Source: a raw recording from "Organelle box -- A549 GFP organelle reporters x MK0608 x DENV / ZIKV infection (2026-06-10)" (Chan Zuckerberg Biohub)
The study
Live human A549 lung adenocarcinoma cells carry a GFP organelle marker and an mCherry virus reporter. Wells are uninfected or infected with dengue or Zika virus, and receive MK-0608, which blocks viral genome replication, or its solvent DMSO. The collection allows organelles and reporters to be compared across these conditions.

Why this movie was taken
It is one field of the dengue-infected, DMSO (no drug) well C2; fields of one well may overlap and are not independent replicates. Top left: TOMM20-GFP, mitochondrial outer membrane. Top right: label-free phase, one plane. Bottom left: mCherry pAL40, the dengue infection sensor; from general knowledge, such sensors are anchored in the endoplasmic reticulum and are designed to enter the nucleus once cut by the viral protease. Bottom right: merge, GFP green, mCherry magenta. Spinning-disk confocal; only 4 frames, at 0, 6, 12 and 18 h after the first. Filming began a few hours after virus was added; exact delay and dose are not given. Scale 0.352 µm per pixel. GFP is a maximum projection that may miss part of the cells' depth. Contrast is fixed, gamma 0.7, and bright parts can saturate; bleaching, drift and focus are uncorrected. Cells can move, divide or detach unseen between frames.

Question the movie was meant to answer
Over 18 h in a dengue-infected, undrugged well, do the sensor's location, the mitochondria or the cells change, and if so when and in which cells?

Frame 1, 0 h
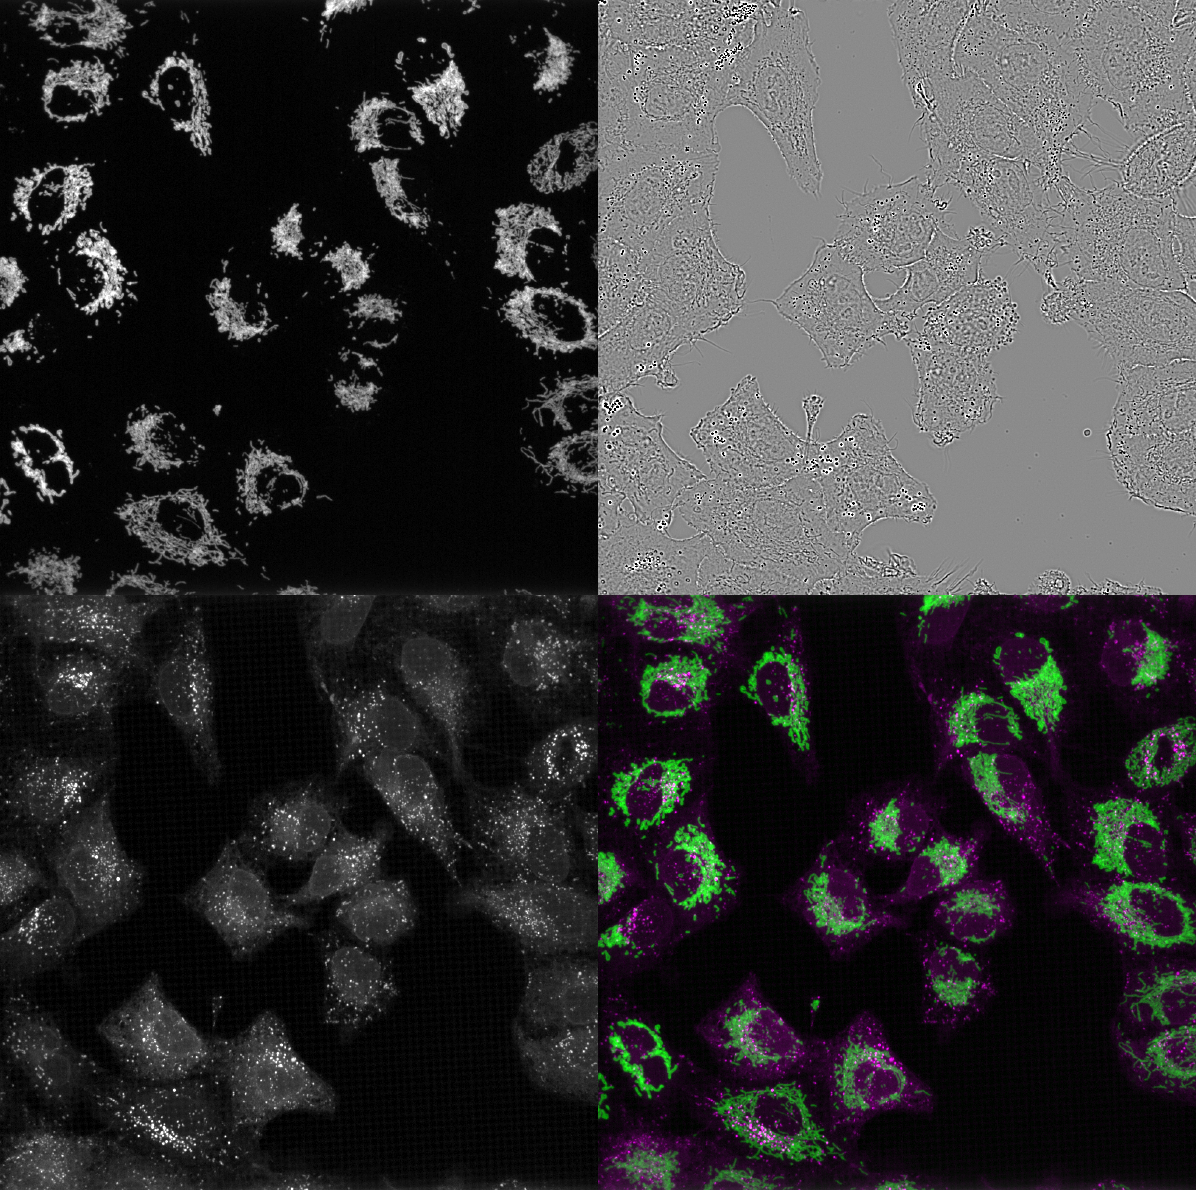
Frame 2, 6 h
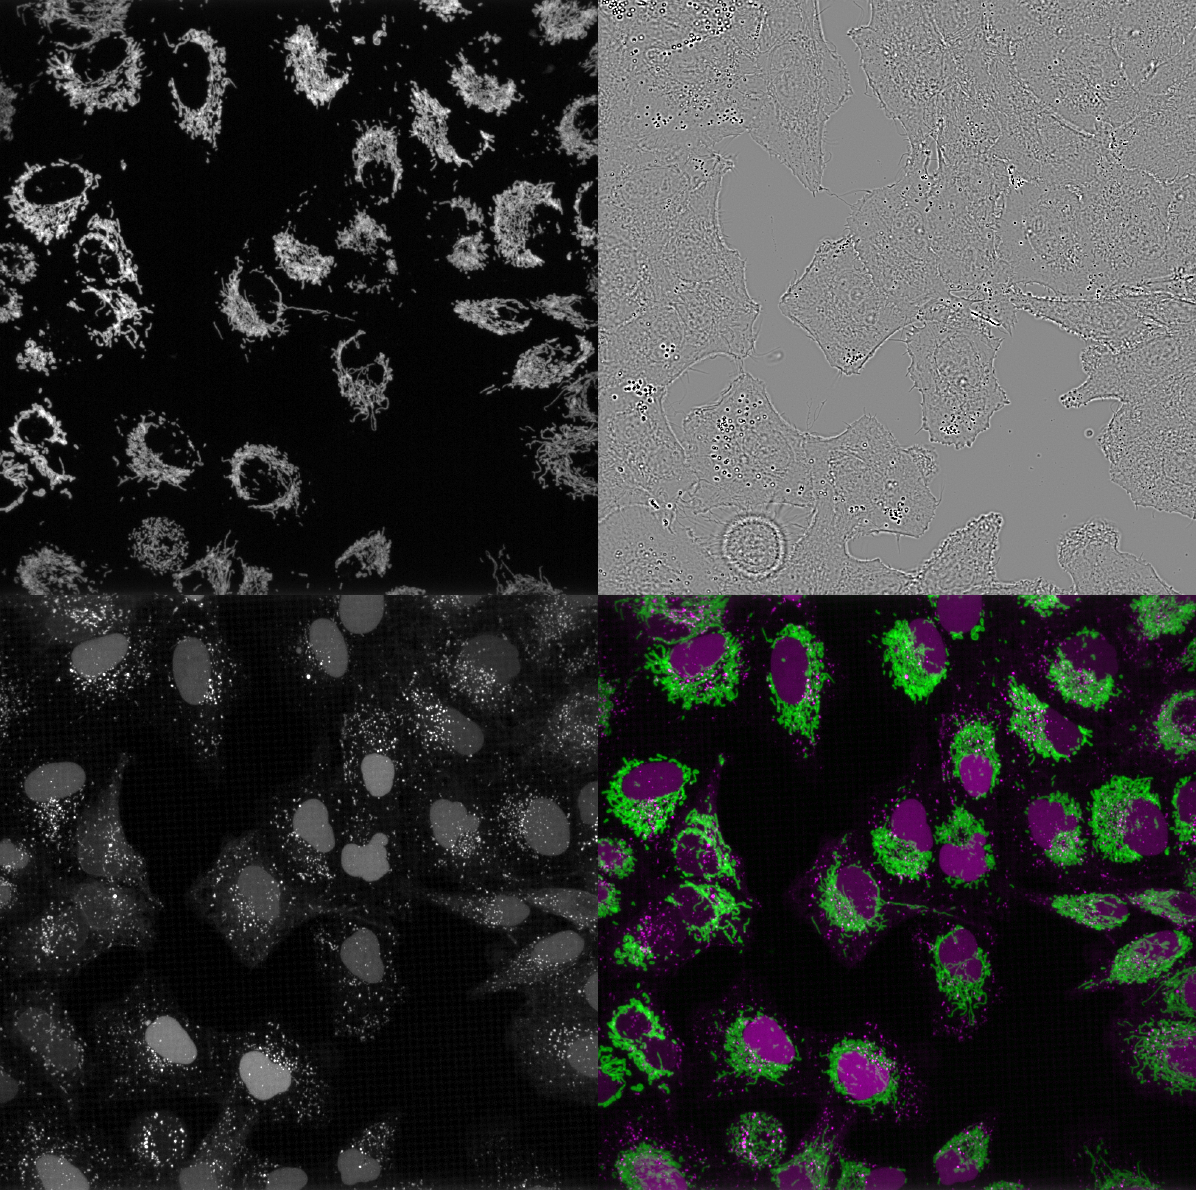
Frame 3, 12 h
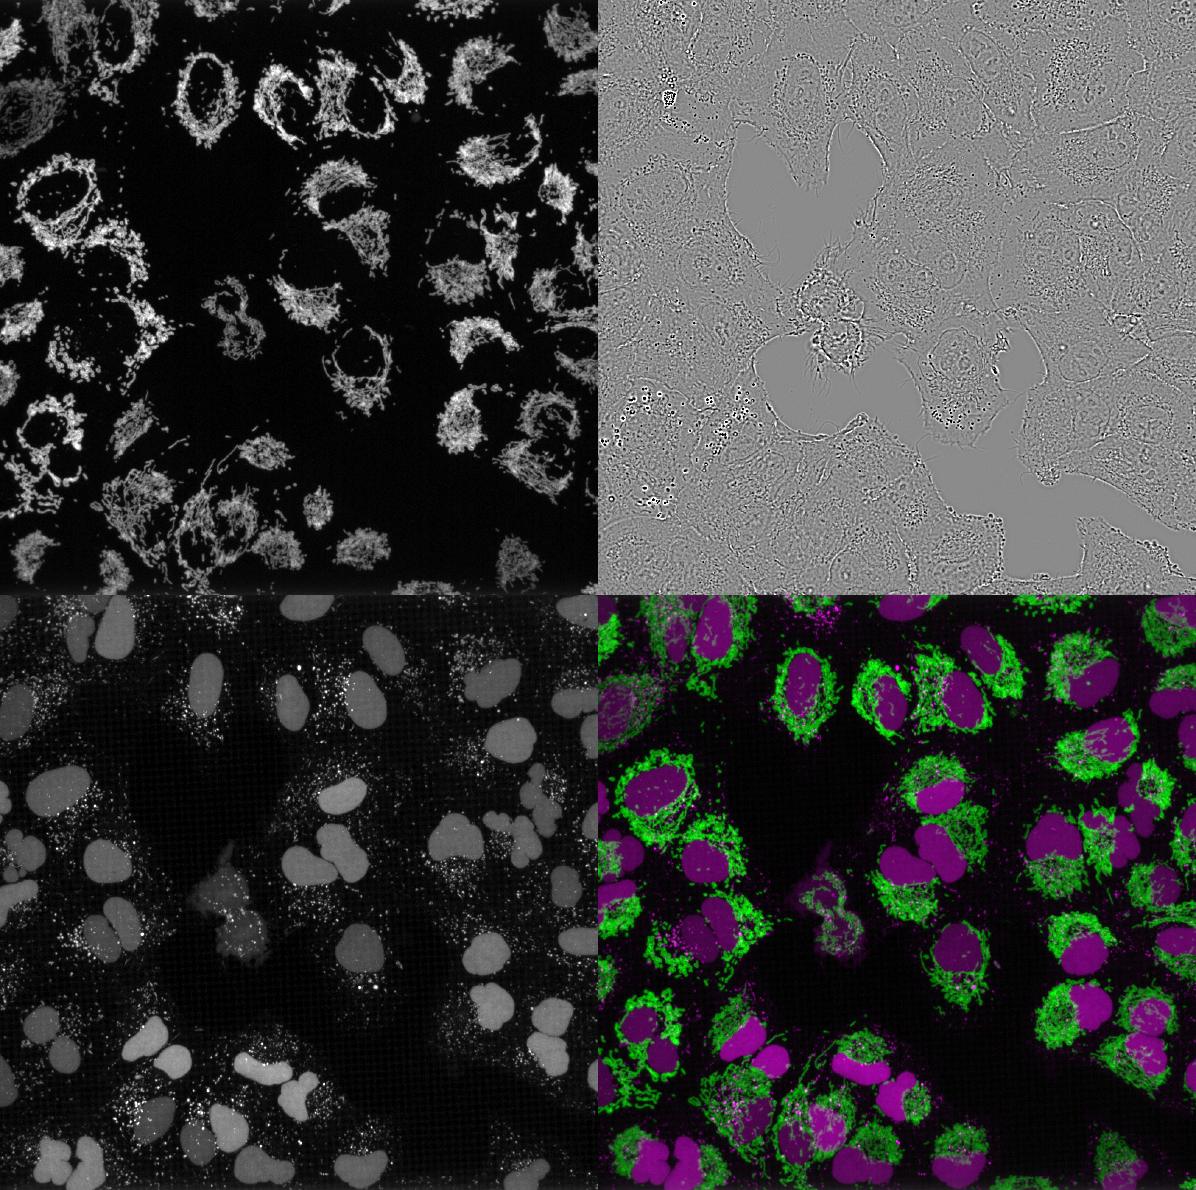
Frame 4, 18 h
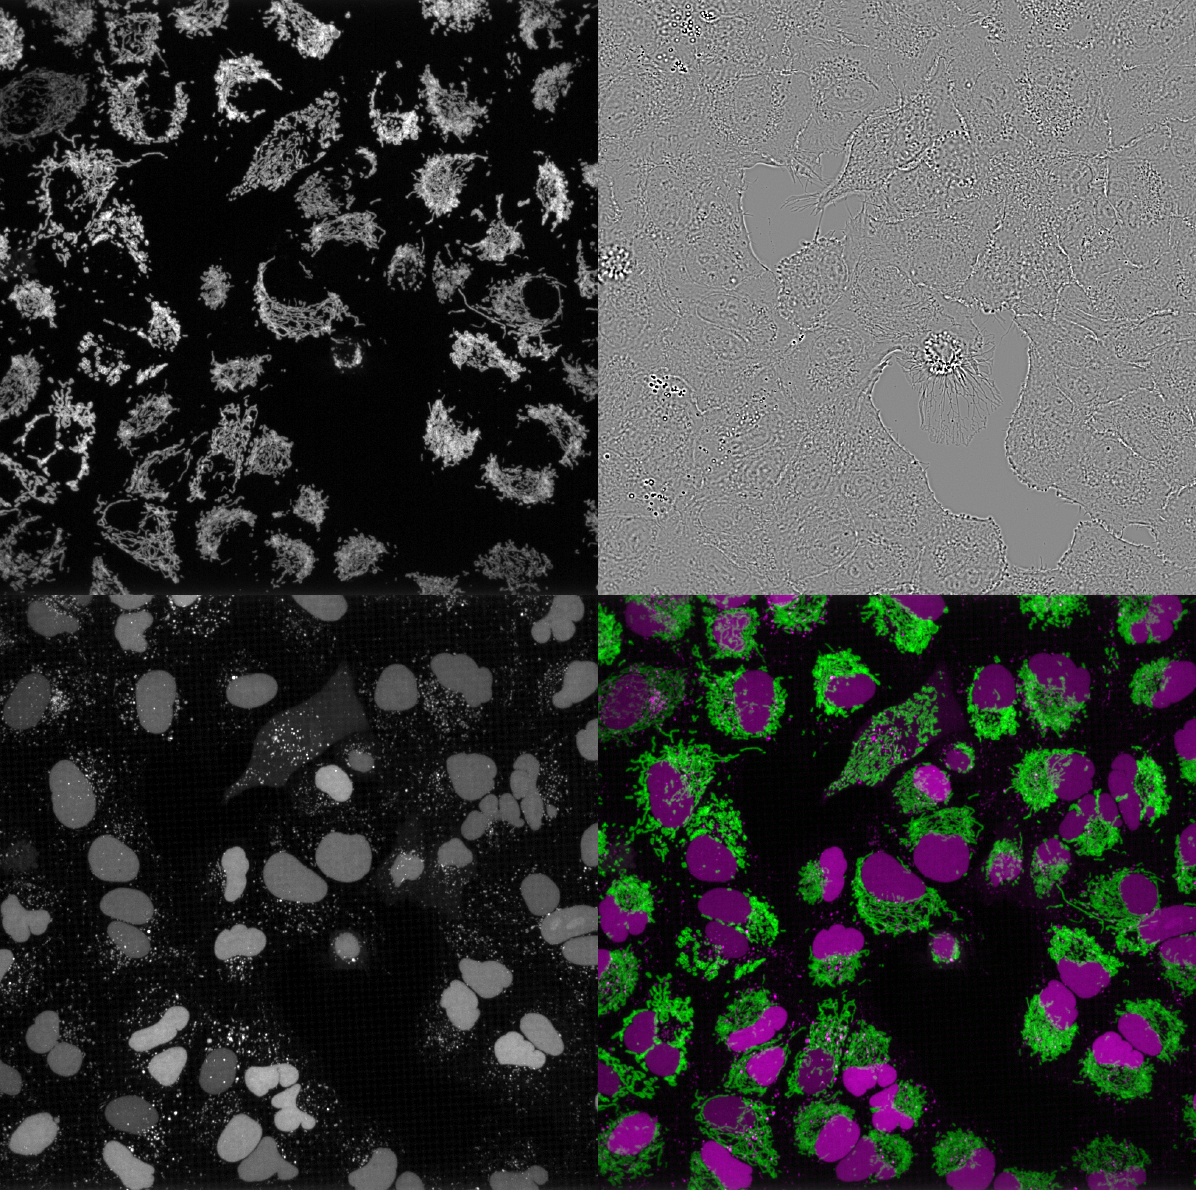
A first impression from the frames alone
Lobed and indented sensor-filled nuclei become common, often with mitochondria massed in the hollow. Seen: one lobed responding nucleus at 6 h, then many two- to several-lobed nuclei at 12 and 18 h, with the dense side of the mitochondrial network often in the indentation. Known: flaviviruses remodel perinuclear ER, and A549 cells can lobe their nuclei after faulty mitosis. Inference: a juxtanuclear organelle mass (viral ER membranes, Golgi, centrosome) may press on the envelope, or division errors accumulate. The filled sensor also makes shapes visible that were hidden at 0 h, so an increase over time is not proven.

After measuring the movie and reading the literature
Some nuclei in dengue-exposed cells are deeply notched
In one film of dengue-infected lung cells, about 7 to 9 of 33 nuclei lit by the infection sensor at 18 hours are deeply notched or lobed, usually towards the side where mitochondria gather, but the film cannot show that infection causes this.

The tests that would tie this to infection are missing: uninfected nuclei are not filled by the sensor, so their shape cannot be counted equally, and no ER, viral, centrosome or DNA marker was filmed. What follows is description, with cause untested.

Seen: in the main field 6 of 31 sensor-filled nuclei at 12 h and 7 to 9 of 33 at 18 h have a notch at least 1.5 um deep; several are horseshoe-shaped or trilobed. Median solidity does not move, and no comparison over time reaches significance. 'Become common' is thus too strong.

The mitochondria do tend to lie on the notched side. Excluding the hollow itself, deep notches face the mitochondrial side in 6 of 6 nuclei at 12 h and 5 of 7 at 18 h. But shallow concavities do so in 14 of 23 and 18 of 26, and the two groups do not differ statistically. Massing of mitochondria at one side is also normal in uninfected cells.

Notched nuclei recur in two more fields of the same well, which is one replicate, and in drug-treated infected wells: about 22 of 90 without drug against 8 of 59 with it, p=0.14. Uninfected fields show beans and binucleate cells; no multi-lobed nucleus was recognised, a weak negative.

Three causes remain. A compact viral ER mass may indent the nucleus, as published for Zika. The shapes may be ordinary A549 shapes revealed by the sensor. Or they may arise at division: one bright nucleus is replaced by two lobed half-sized ones, but another pair stays nearly smooth; overall 4 of 8 presumed daughters are lobed at 12 h, indented nuclei without siblings exist, and deep-notched nuclei are not smaller. Lineages are inferred across 6 h gaps.

Imaging can produce part of this. GFP is a maximum projection, which can lay mitochondria over or beside a nucleus; if the sensor panel is also projected (not stated), overlapping nuclei or lobes at different depths could merge. Puncta on edges and touching nuclei did create false notches. Grooves and separate lobes visible by eye make a pure artefact unlikely. Six-hour gaps hide how the shapes form.

The nearest paper opened is PMC8699624: bean-shaped nuclei beside flavivirus viroplasms. What is left as new is small: multi-lobed nuclei in live dengue-exposed A549 cells, without proof that dengue causes them. A DNA marker and an ER marker at 10-minute intervals, in infected and uninfected wells, would settle it.

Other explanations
1. Baseline A549 shape revealed by the filled sensor, about 35%. For: uninfected beans and binucleate cells, uninfected one-sided mitochondria, no significant time or drug effect. Against: no multi-lobed nucleus recognised in 2 uninfected fields, a weak negative. 
2. Lobing by nuclear re-formation after division, about 20%. For: M (232 um2) at 6 h is replaced by two equally bright half-sized nuclei (147+146), solidity 0.86 and 0.84; bottom-left pair P is 0.91 and 0.88; the 12 h dividing doublet is probably nuclei 9 and 10 at 18 h (0.93, 0.93). Against: L's presumed daughters are 0.94 and 0.96; dim pair 30/31, possibly daughters of the cell rounded at 6 h, is 0.94 and 0.96. So at 12 h only 4 of 8 presumed daughters fall below 0.93; nuclei 7 and 12, with no visible sibling, are indented; deep nuclei are not smaller. Lineage is inferred across 6 h gaps. 
3. Artefact (touching nuclei, puncta on edges, overlap in projection), about 5% as the whole cause. It does explain 22 and 23 at 12 h and O, Q, probably I and T at 6 h. 
4. Dying nuclei: unlikely; networks are dense and cells flat in phase.

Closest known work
Nearest: PMC8699624, opened by passages. In Zika-infected SNB19 cells the ER condenses into a toroidal viroplasm and the nucleus is 'typically distorted into a concave bean-like shape' next to it; DENV-2 forms similar viroplasms, mature at 48 h; the few mitoses looked normal. Captions of its Figure 1 suggest it is shown. Same: concave nucleus beside a juxtanuclear mass. Different here: A549, live, TOMM20, no viroplasm marker, some multi-lobed nuclei. Left as new: only multi-lobed forms in A549, with infection as cause unproven. 
PMC10754076, opened by passages: replication compartments converge beside the nucleus; nuclear shape not found in passages. 
PMC9640912, opened by passages: ER-anchored dengue sensor enters the nucleus from about 8 h; nuclear lobing not found in passages. 
PMC5303270, opened by keyword only: abstract reports extra centriolar foci and spindle mispositioning with Zika; no nuclear-shape match. 
PMC5180086, not opened, abstract only: Zika mitotic abnormalities in neural progenitors.

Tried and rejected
Automatic segmentation of all frames: fails before the sensor fills the nucleus. Local normalisation of uninfected sensor images: not good enough for a rate. Size as a proxy for recent division: no difference. Alignment as a special feature of deep notches: not supported against shallow nuclei. Drug effect and rise over time: not significant. Nucleus G (0.90 at 6 h) is probably one of nuclei 10 or 11 at 12 h (0.95, 0.94) by position, so lobing may also be transient. Literature searches for dengue nuclear lobing in A549 or after mitosis gave no direct report.

